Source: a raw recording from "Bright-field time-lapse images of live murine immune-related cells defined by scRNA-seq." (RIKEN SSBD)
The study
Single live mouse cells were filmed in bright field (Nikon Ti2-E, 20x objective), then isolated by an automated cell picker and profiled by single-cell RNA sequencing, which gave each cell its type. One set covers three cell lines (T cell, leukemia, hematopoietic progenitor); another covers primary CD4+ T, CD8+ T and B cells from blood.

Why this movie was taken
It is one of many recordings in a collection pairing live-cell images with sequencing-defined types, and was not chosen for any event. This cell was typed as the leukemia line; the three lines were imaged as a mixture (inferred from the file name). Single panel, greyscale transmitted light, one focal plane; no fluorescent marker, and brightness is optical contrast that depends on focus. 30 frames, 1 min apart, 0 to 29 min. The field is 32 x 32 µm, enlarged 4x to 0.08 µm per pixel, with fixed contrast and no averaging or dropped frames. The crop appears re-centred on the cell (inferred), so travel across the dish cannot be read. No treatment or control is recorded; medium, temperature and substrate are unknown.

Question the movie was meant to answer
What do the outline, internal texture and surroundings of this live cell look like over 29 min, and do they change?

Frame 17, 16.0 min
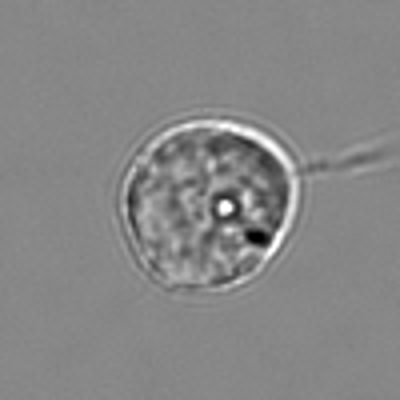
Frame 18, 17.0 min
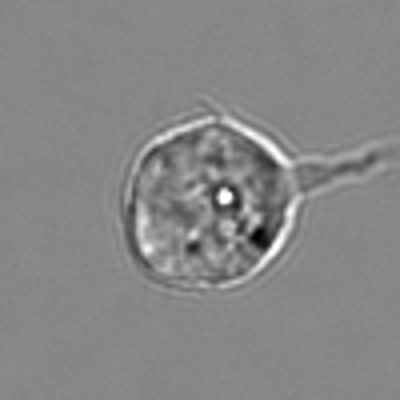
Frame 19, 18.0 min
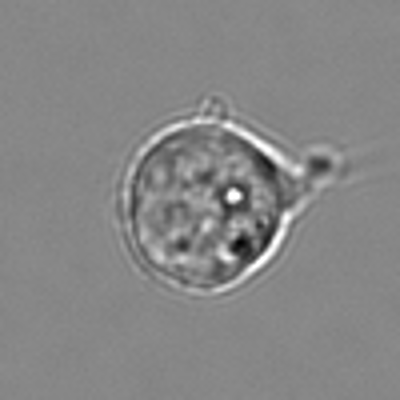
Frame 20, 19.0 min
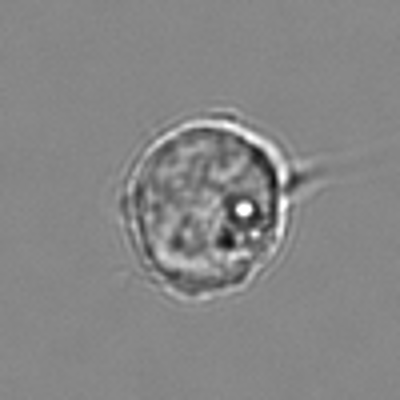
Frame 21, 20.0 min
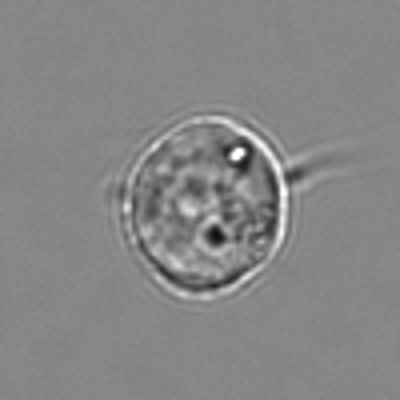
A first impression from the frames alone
Pulls at the process root grow, then stop, and the cell's interior changes character within two minutes. Seen: the process alternates between slack (kinked at 8 min, gently bent at 14-15 min) and apparently loaded (root corner at 12-13 and 16 min, large cone at 17-18 min). The cone is gone at 19 min and no comparable cone or root corner returns in the last 10 min. Several changes cluster at 17-20 min: the strand fades, the granule leaves the margin, the refractile body jumps and begins changing optical appearance, and the internal texture becomes coarser. Inference: these may be one mechanical event, such as tension building along the process and then being released (far-end detachment, strand thinning or cortical relaxation), which frees the cell to tilt or reorganise. The notes treat these changes mostly one by one. A focus drift at the same time could explain the fading and the texture, but not the loss of the cone.

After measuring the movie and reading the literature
Material surges along a cell's thread, then withdraws
In one round mouse leukaemia cell, a thin thread twice looks dark for several micrometres and then pale again, the second time ending with a cone and a bead at its root; within about two minutes two bodies inside the cell also shift, but whether one caused the other was not tested.

First, what is missing. Force, strand content, the far end and stage focus could not be tested, and the evidence is one strand in one cell. The full cluster was seen in 1 of 6 movies, this one included.

The first reader saw pulls on a strand that grew until 17-18 min and stopped, with the interior changing at once. Part holds. At 17-18 min a clear cone forms at the root, with a bead at 18 min; by 19 min the cone is gone. Summed strand contrast falls from 814-1412 at 14-18 min to 255 at 19 and 95 at 22. Between 19 and 20 min the bright body moves 4.4 um against a median 0.66 um, assuming it is the same body: the tracker's window was widened there and a paler spot stays near the centre. The dark granule moves inward over 18-20 min, on top of a longer trend.

The history is not a steadily growing pull. Dark reach runs 1.6 um, at least 7.7 um at 7-9 min, 1.6 um at 12 min, about 7 um at 14-17 min, 2.1 um at 19 min, 3.0 at 20 and zero at 22-24 min. A faint strand stays on the right side, though its measured angle shifts by several degrees or more at low signal. I read this as content extending along a lasting strand and drawing back, twice; that it is cytoplasm or actin is inferred. Two excursions are not a rhythm (p=0.14).

Nor does the interior change only then. Coarse texture rises from about 15 min (CI 13-16), before the cone; only its length scale steps near 19 min. By eye the vesicle patch stays put, against a large roll, but its tracker failed.

Focus remains a real rival. Rim width is unchanged, but that test is near pixel size and had no positive control; the rim dims (p=0.02) and reach correlates with rim brightness (rho=0.39, p=0.03). Against uniform defocus, the strand is dark near the root and abruptly faint beyond at 12 and 18 min. Cropping and enlargement cannot make the cone; one frame per minute cannot give direction.

By eye, 2 of 5 other movies, both leukaemia, show faint strands with transient root cones; filling was measured in none and the organelle jump seen in none.

The record is silent. Nearest in print are pulled axon nanotubes in which actin grows and retracts in cycles (PMC13578904), though retraction there is near zero at the base. What is left is a possible unlabelled case of a known behaviour; the organelle link is an untested coincidence.

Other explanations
1. Strand leaving the focal plane, or stage focus drift (0.20): for, faint double line late, rim dims, reach correlates with rim brightness, bright body changes contrast. Against, abrupt dark/faint borders within one frame and loss of the cone. Rim width did not change, but that test is weak. 2. Tension release without detachment, freeing the cell to tilt or roll (0.15): for, bright body moves across the strand direction and changes contrast, granule moves at 18-20 min, strand angle shifts. Against, by eye the fine vesicle patch stays right-lower through 18-25 min; the automatic tracker of that patch failed after 19 min, so this is not measured. Texture began to change earlier. 3. Far-end detachment (0.05): against, a faint strand remains on the right side to 29 min; the far end is outside the crop, so partial slip is not excluded. 4. Outgoing bleb or pseudopod at the root, unrelated to strand content (0.05): cone then bead fits it too, and one frame per minute cannot give direction.

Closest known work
Nearest: PMC13578904 (opened by passages): nanotubes pulled from chick neuron axons; actin grows and retracts in cycles, localized peaks drift to the base, little signal remains beyond the retraction front, with load-and-fail force. Same: out-and-back content of a lasting tube, lumps nearer the cell with time, empty distal part. Differs: neuron, pulled by bead or needle, actin labelled, force measured; retraction there is near zero at the base, whereas here lumps seem to reach the root; no cone or organelle shift in the passages read. Left as new: only that a similar pattern may occur, unlabelled, in one unmanipulated leukaemia cell. PMC8960877 (opened by passages): tethers fill with F-actin, buckle, coil, shorten and pull; inward bead transport 150 nm/s, about eight times faster than my uncertain 1.1 um/min. PMC5352373 (opened by passages): human AML cells with 10-100 um nanotubes and a knob; no filling cycles in the passages read. PMC8230032 (opened by passages): neutrophil tethers; says actin inside them had not been demonstrated. PMC3656870, PMC8833474, PMC7617726: not opened, search openings only.

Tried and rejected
First polar segmentation failed (frame 14 min lost, radii wrong); discarded. Periodicity not significant (p=0.14). Vesicle-patch tracker jumped to other features after 19 min; not used. Bright-body tracker used only to 21 min; window widened at the jump. Granule tracker started off target at 0 min. Opened-mask cone area is contaminated by thick strand and side protrusions. The texture cross-correlation call returned nothing; no claim rests on it. Rim width as proof of constant focus: downgraded, no positive control. Processing: crop, re-centring, 4x bicubic enlargement and 1-min sampling cannot create the cone or organelle displacement, and no frames were averaged; but the frame edge caps reach near 7.7 um, one focal plane can mimic fading, bicubic ringing or defocus can give double lines, and sampling can alias direction.

